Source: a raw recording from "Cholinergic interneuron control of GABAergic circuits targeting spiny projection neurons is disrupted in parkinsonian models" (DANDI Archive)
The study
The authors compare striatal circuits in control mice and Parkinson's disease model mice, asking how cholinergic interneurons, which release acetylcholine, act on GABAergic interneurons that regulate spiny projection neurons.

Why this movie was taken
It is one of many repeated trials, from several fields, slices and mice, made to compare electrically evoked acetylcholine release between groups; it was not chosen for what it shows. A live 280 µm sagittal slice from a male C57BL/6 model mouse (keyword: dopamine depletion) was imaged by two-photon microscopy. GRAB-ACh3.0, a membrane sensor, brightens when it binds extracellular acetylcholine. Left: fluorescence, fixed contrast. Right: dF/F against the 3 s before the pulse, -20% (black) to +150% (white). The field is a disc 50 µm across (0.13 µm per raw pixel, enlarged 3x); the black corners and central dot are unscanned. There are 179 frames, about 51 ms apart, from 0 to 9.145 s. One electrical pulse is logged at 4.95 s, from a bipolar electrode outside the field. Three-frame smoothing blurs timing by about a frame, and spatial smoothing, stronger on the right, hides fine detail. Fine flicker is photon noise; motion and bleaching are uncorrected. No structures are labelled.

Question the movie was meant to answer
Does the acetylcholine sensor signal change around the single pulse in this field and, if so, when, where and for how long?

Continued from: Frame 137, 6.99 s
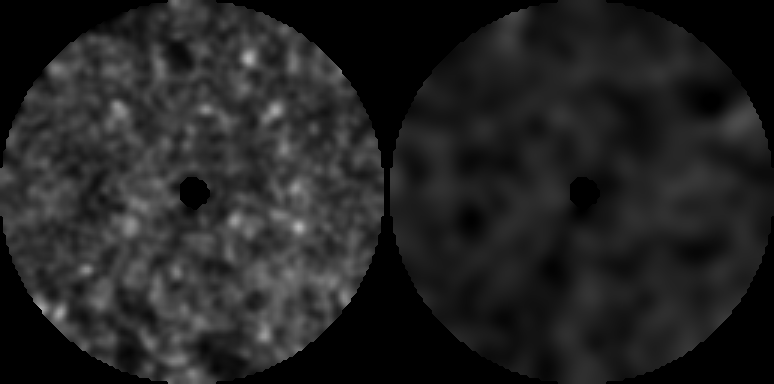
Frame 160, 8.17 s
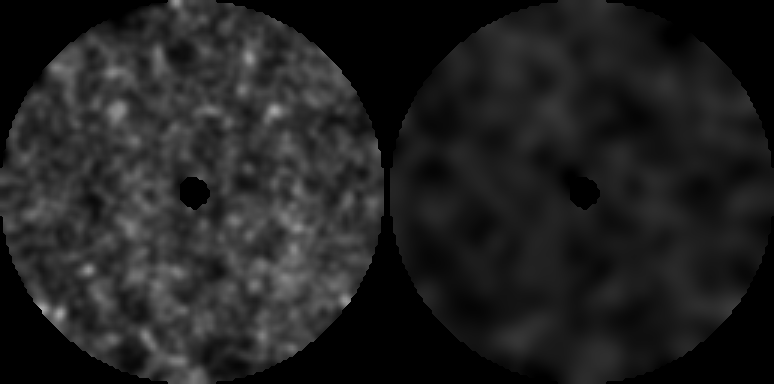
The striatal neuropil stays at its resting acetylcholine level from 2 to 3.2 s after the pulse, with no release or pause detectable. GRAB-ACh3.0 dF/F drifts from about zero to -2% across the field. A faint lightening on one side of centre at 7.19 s, including the border of the unscanned spot, is mostly gone by 7.40 s and no stronger than pre-pulse flicker. A release large enough to register should have faded there over several frames, so noise is the simpler reading.

The slow tail of the evoked signal has now ended: what remains is a slight fall in line with the pre-pulse bleaching trend. A pause would be expected to recover, and this fall does not. It gives no sign that the pulse left the cholinergic axons releasing at a lastingly different rate, although a small change in tone could escape this sensor.

The tissue too is nearly back in place, within about 0.1 µm, and its bright puncta and dark patches near the lower edge lie where they did before the pulse. One punctum to the side of centre dims after 7.19 s without a matching regional fall, again showing that single-spot brightness is a poor measure of acetylcholine.

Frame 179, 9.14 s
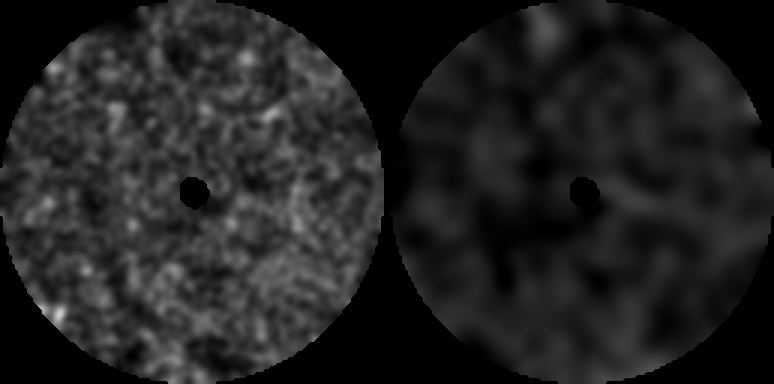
The striatal neuropil stays at its resting acetylcholine level to the end, about 4.2 s after the pulse, with no second field-wide release or shared dip. GRAB-ACh3.0 dF/F holds near -2% on average, as slow bleaching predicts. The final frame is more mottled, with light and dark patches side by side, probably because smoothing has no later frame to average.

A light patch near the upper rim at 8.63 s is absent at 8.99 s and returns in nearly the same place at 9.14 s. Repeated release from one varicosity cluster is conceivable, but the recording ends before any decay can be followed, and rim noise is simpler.

In this trial, then, the cholinergic axons give one brief, field-wide response to the pulse: the sensor peaks within about 0.1 s, fades at first with a time constant near 200 ms, and loses its last few percent over 1.5-2 s. The slice also shifts by about 0.8 µm with the pulse and slides back over the next 2 s, so fine local patterns are unreliable while the field average is sound. Whether dopamine depletion altered that response cannot be told from one trial.

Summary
In the striatum, cholinergic interneurons release acetylcholine from dense axonal arbors. Acetylcholinesterase clears it, and GRAB-ACh3.0 reports the balance, filtered by its binding kinetics. From 0 to 4.83 s the neuropil showed no burst or pause above noise; the signal only slid from about +6% to -2%, as bleaching would produce.

Around the logged pulse, acetylcholine rose across the whole field. dF/F averaged about 20% in the inner neuropil at 4.88 s, 75% at 4.93 s and 100% at 4.98 s; the rim followed one frame later, reaching 89% at 5.03 s. Scan order probably explains this lag better than spread from the centre, since other fields, controls included, show the same pattern. Many varicosities probably released almost together, directly or through other stimulated axons.

The signal then fell smoothly, at first with a time constant near 200 ms: inner dF/F was about 67% at 5.09 s and 16% at 5.39 s. A weak tail followed, with the field average still about 5% above the pre-pulse level at 5.96 s and gone by about 7 s. The fast phase fits rapid breakdown and sensor unbinding; the cause of the tail is unknown. No second field-wide release or dip followed before 9.14 s.

The slice also moved. The whole plane shifted by about 0.8 µm with the pulse and slid back over about 2 s.

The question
Yes: this movie clearly shows a brief, field-wide sensor increase around the pulse. The frames from 4.88 to 5.03 s show the rise and peak, those from 5.09 to 5.60 s most of the decay, and those from 5.96 to about 7 s the last of it. Movement does not explain the rise: the field average is unchanged when the tissue is realigned, and another field that moved only about 0.1 µm rose as much. Most of the response is over within 0.5 s, and its tail lasts 1.5-2 s. Once realigned, even the dark area near the lower edge responds about as much as the rest.

Exact onset is only partly answered. The 4.88 s label precedes the logged pulse by 0.07 s, but smoothing and frame timing blur it, so this is not evidence for earlier release. Release sites, the true duration of acetylcholine and any effect of dopamine depletion cannot be determined from this trial.

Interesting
1. One side of the field decayed more slowly. The two sides were close at the peak (about 89% against 82%) but apart at 5.19 s (45% against 35%) and 5.60 s (12% against 4%), even after realignment. This could mean slower clearance or lingering release there rather than a larger initial response. Confidence is moderate that the difference is real in this trial and low as to its cause, since a change of focus could contribute. Averaging trials with focus monitored, calibrating with saturating acetylcholine and partly blocking acetylcholinesterase would test this.

2. No field-wide dip or rebound followed the response (5.96-9.14 s). The cholinergic cells may not have paused together, a short pause may have been hidden under the decay and tail, or resting tone may be too low for the sensor to show it. I am fairly sure no large dip occurred, but unsure why. Cell-attached recording during imaging, plus a muscarinic antagonist to measure tone-dependent sensor signal, would help.

3. The tissue shift coincided with the pulse and outlasted most of the acetylcholine signal. It made an elongated patch near the lower edge reach the display limit at 5.03 s; realignment removes most of that excess, so the patch is poor evidence for clustered varicosities. I am confident of the movement but not of its cause. Stimulating with release blocked would show whether it needs transmission or is mechanical or electrical.

